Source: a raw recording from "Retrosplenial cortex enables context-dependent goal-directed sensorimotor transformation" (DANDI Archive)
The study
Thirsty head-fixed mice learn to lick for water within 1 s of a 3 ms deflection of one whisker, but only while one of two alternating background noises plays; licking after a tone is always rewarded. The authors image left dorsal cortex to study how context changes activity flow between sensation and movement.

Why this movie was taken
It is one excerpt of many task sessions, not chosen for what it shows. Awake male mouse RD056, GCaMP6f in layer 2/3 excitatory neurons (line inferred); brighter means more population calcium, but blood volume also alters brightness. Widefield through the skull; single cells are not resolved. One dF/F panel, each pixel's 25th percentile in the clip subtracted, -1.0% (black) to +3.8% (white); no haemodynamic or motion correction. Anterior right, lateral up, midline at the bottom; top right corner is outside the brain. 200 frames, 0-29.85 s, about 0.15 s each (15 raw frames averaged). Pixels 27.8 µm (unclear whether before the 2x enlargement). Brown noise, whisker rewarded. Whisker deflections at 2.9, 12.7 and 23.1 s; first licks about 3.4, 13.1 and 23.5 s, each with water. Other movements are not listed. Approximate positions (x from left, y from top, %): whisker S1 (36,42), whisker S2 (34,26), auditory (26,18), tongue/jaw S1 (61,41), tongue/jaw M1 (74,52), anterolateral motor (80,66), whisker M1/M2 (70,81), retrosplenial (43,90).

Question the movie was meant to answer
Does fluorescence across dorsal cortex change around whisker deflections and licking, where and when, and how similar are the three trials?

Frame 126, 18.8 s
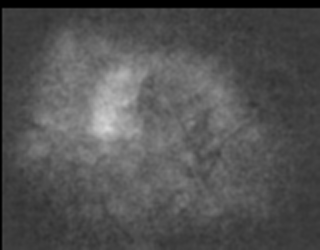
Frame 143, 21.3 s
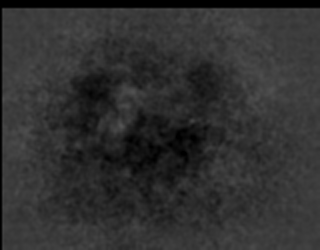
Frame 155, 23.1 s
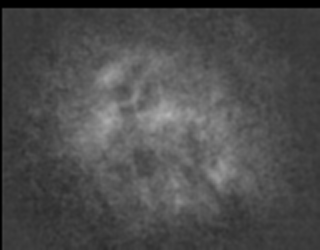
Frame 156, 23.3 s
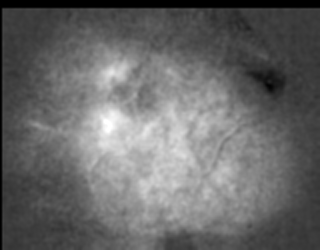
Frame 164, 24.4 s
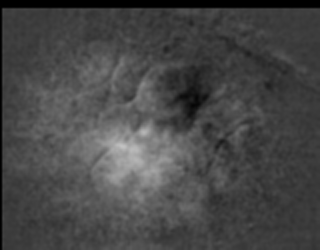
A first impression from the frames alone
Two unprompted bursts repeat the touch sequence from whisker to limb cortex. At 18.8-19.2 s and 28.8-28.9 s no deflection is listed, yet activity begins in posterior or posteromedial whisker S1 and near S2, then fills sensorimotor cortex within about one frame, as after touches 2 and 3. At 18.8 s the whisker band precedes the lateral frontal dark streak, so motion alone is a poor explanation for the start. Both bursts also come about 6 s after a touch, though nothing similar follows touch 1 at that delay. Self-generated whisking or self-touch, an unlisted lick attempt, or replay of the learned sensorimotor sequence could each cause this (inference). Movement-linked spread is known from other work, so the novelty lies in the whisker-first order without a stimulus.

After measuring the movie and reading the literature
Two unprompted cortical bursts resemble lick-like movements
In 2 of 2 bursts between trials in one clip, the mouse's whisker touch area brightened up to one 0.15 s frame before a wide burst carrying the movement marks seen during rewarded licking, which fits an unlisted lick or face movement better than a replay of the touch response.

The decisive tests, lick sensor and face video aligned to full-rate images, could not be run, and the one other clip of this mouse came out against a general rule. The claim kept is narrow: in 2 of 2 streak-bearing bursts of one clip, whisker S1/S2 rises before limb and tongue/jaw motor cortex, at the limit of one 0.15 s frame.

The mouse licks after a whisker touch. Two strong bursts occur between trials with no listed stimulus. One frame before the main movement sign, whisker cortex has reached 61% and 77% of its peak, limb cortex 21% and 52%, frontal cortex 21% and 61%. Shifting the regions to 25 positions keeps whisker ahead of limb and tongue/jaw motor cortex in at least 24. Whisker motor cortex is later in the first burst, but not in the second (5 of 25).

The likeness to touch is weak evidence. Each real touch correlates near zero with the mean of the other two at onset. The bursts rank high against touches 2 and 3, yet event-free frames come close. Likeness grows one frame later, when movement is present.

Both bursts carry the dark frontal streak and shifted vessels seen with 3 of 3 rewarded licks, but for a shorter time. That fits a lick attempt or jaw movement; which one is inferred. Slight movement signs may already exist in the first frame, so whisker activity and movement are not ordered.

Evidence against: in the second clip of this mouse, 0 of 6 streak dips outside the hit had a clear whisker rise beforehand; they began in limb cortex, auditory/lateral cortex or nowhere clear. In the main clip, 4 of 6 unprompted whisker-jump clusters had no streak, and two other bursts were as large as the second one without the streak or the whisker lead. Chance pairing of 2 of 2 is about 0.0025, calculated after seeing the events.

Frame averaging hides the order. Uncorrected blood and motion probably add to the broad fill, as GFP mice brighten at licks and tone responses. Yet 0 of 5 GFP events were clearly whisker-first.

The source paper aligns imaging to stimuli and uses zero-lag correlation in the quiet window; I found nothing on such bursts. The nearest known result is PMC4915810: S1 neurons projecting to S2 depolarise about 260 ms before spontaneous unrewarded licks. What remains new is a wide-field order in two events. Touch-like spontaneous whisker motifs are also known.

Conclusion: an unlisted face movement with early whisker excitation, about 70%; a lick specifically, about 50%. Replay is not supported.

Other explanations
1. Whisking or self-touch drives the whisker signal first. Counted within the main account (a face movement); about 35% as the start. For: wS1/wS2 lead. Against: no whisker record.
2. Internally generated whisker event that triggers spread or a lick: about 12%. For: whisker leads limb and tjM1 in 2 of 2 bursts. Against: 4 of 6 whisker-jump clusters have no streak; movement may already have begun in f126/f193.
3. Chance pairing of a common whisker fluctuation with a movement: about 8%. For: six clusters in 30 s; 0 of 6 in the other clip. Against: post hoc chance about 0.0025.
4. Motion or blood alone: about 5%. For: GFP brightening. Against: 0 of 5 GFP events clearly whisker-first; f126 focal at wS1/wS2.
5. Unlisted whisker stimulus: about 3%. Against: listed trials are about 10 s apart with a 6-10 s interval.
6. Replay of the learned touch-to-lick sequence: about 2%. For: high map rank against touches 2+3. Against: touch maps disagree with each other; n=2; no pre-training baseline or timing test.

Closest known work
Nearest: PMC4915810 (opened): trained mice, whisker-detection task; S2-projecting S1 neurons depolarise from about 260 ms before tongue-spout contact in spontaneous unrewarded licking. Same: whisker S1 active before an unprompted lick. Differs: single cells; left as new here is only a wide-field order in two events with no confirmed lick.
PMC8788860 (opened): GCaMP6f, false-alarm licks with no stimulus; S1-to-S2 neurons more excited. Differs: two-photon, S1 only.
PMC7026117 (opened): spontaneous wide-field activity matched to whisker-touch templates in anaesthetised and quietly awake mice. Differs: voltage dye, no task or movement link.
PMC8285666 (opened): wide-field whisker-lick task; delay activity largely follows movement; tdTomato control has some positive signals. Differs: stimulus-aligned.
PMC7332290 (opened): head-fixed GCaMP with spontaneous and early-lick signals. Differs: vibration cue, averages.
PMC6859494 (opened): spontaneous-lick responses in tjM1 and wS1 cells.

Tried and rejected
- Template matching as evidence of replay: rejected, since real touches do not match each other at onset.
- Claim that other whisker surges lead to no comparable fill: wrong. The bursts at 6.0-6.3 and 15.6 s are as large as B, so I dropped it.
- Face-S1 spot before both bursts (f124, f191; z 3.7 and 2.6): f106-107 also exceed 3, not claimed.
- Fixed 6 s delay: n=2, not testable.
- Repeated frames: none; saturation 0.05% of pixels.
- Automatic streak threshold missed all dips but the hit in 16214831 (noise 0.30 against 0.10 in the main clip); the six others were chosen by eye from the trace. The chance figure is post hoc and assumes independent frames.
- GFP lick/tone events: 5 checked, with frames taken near licks or tone responses.

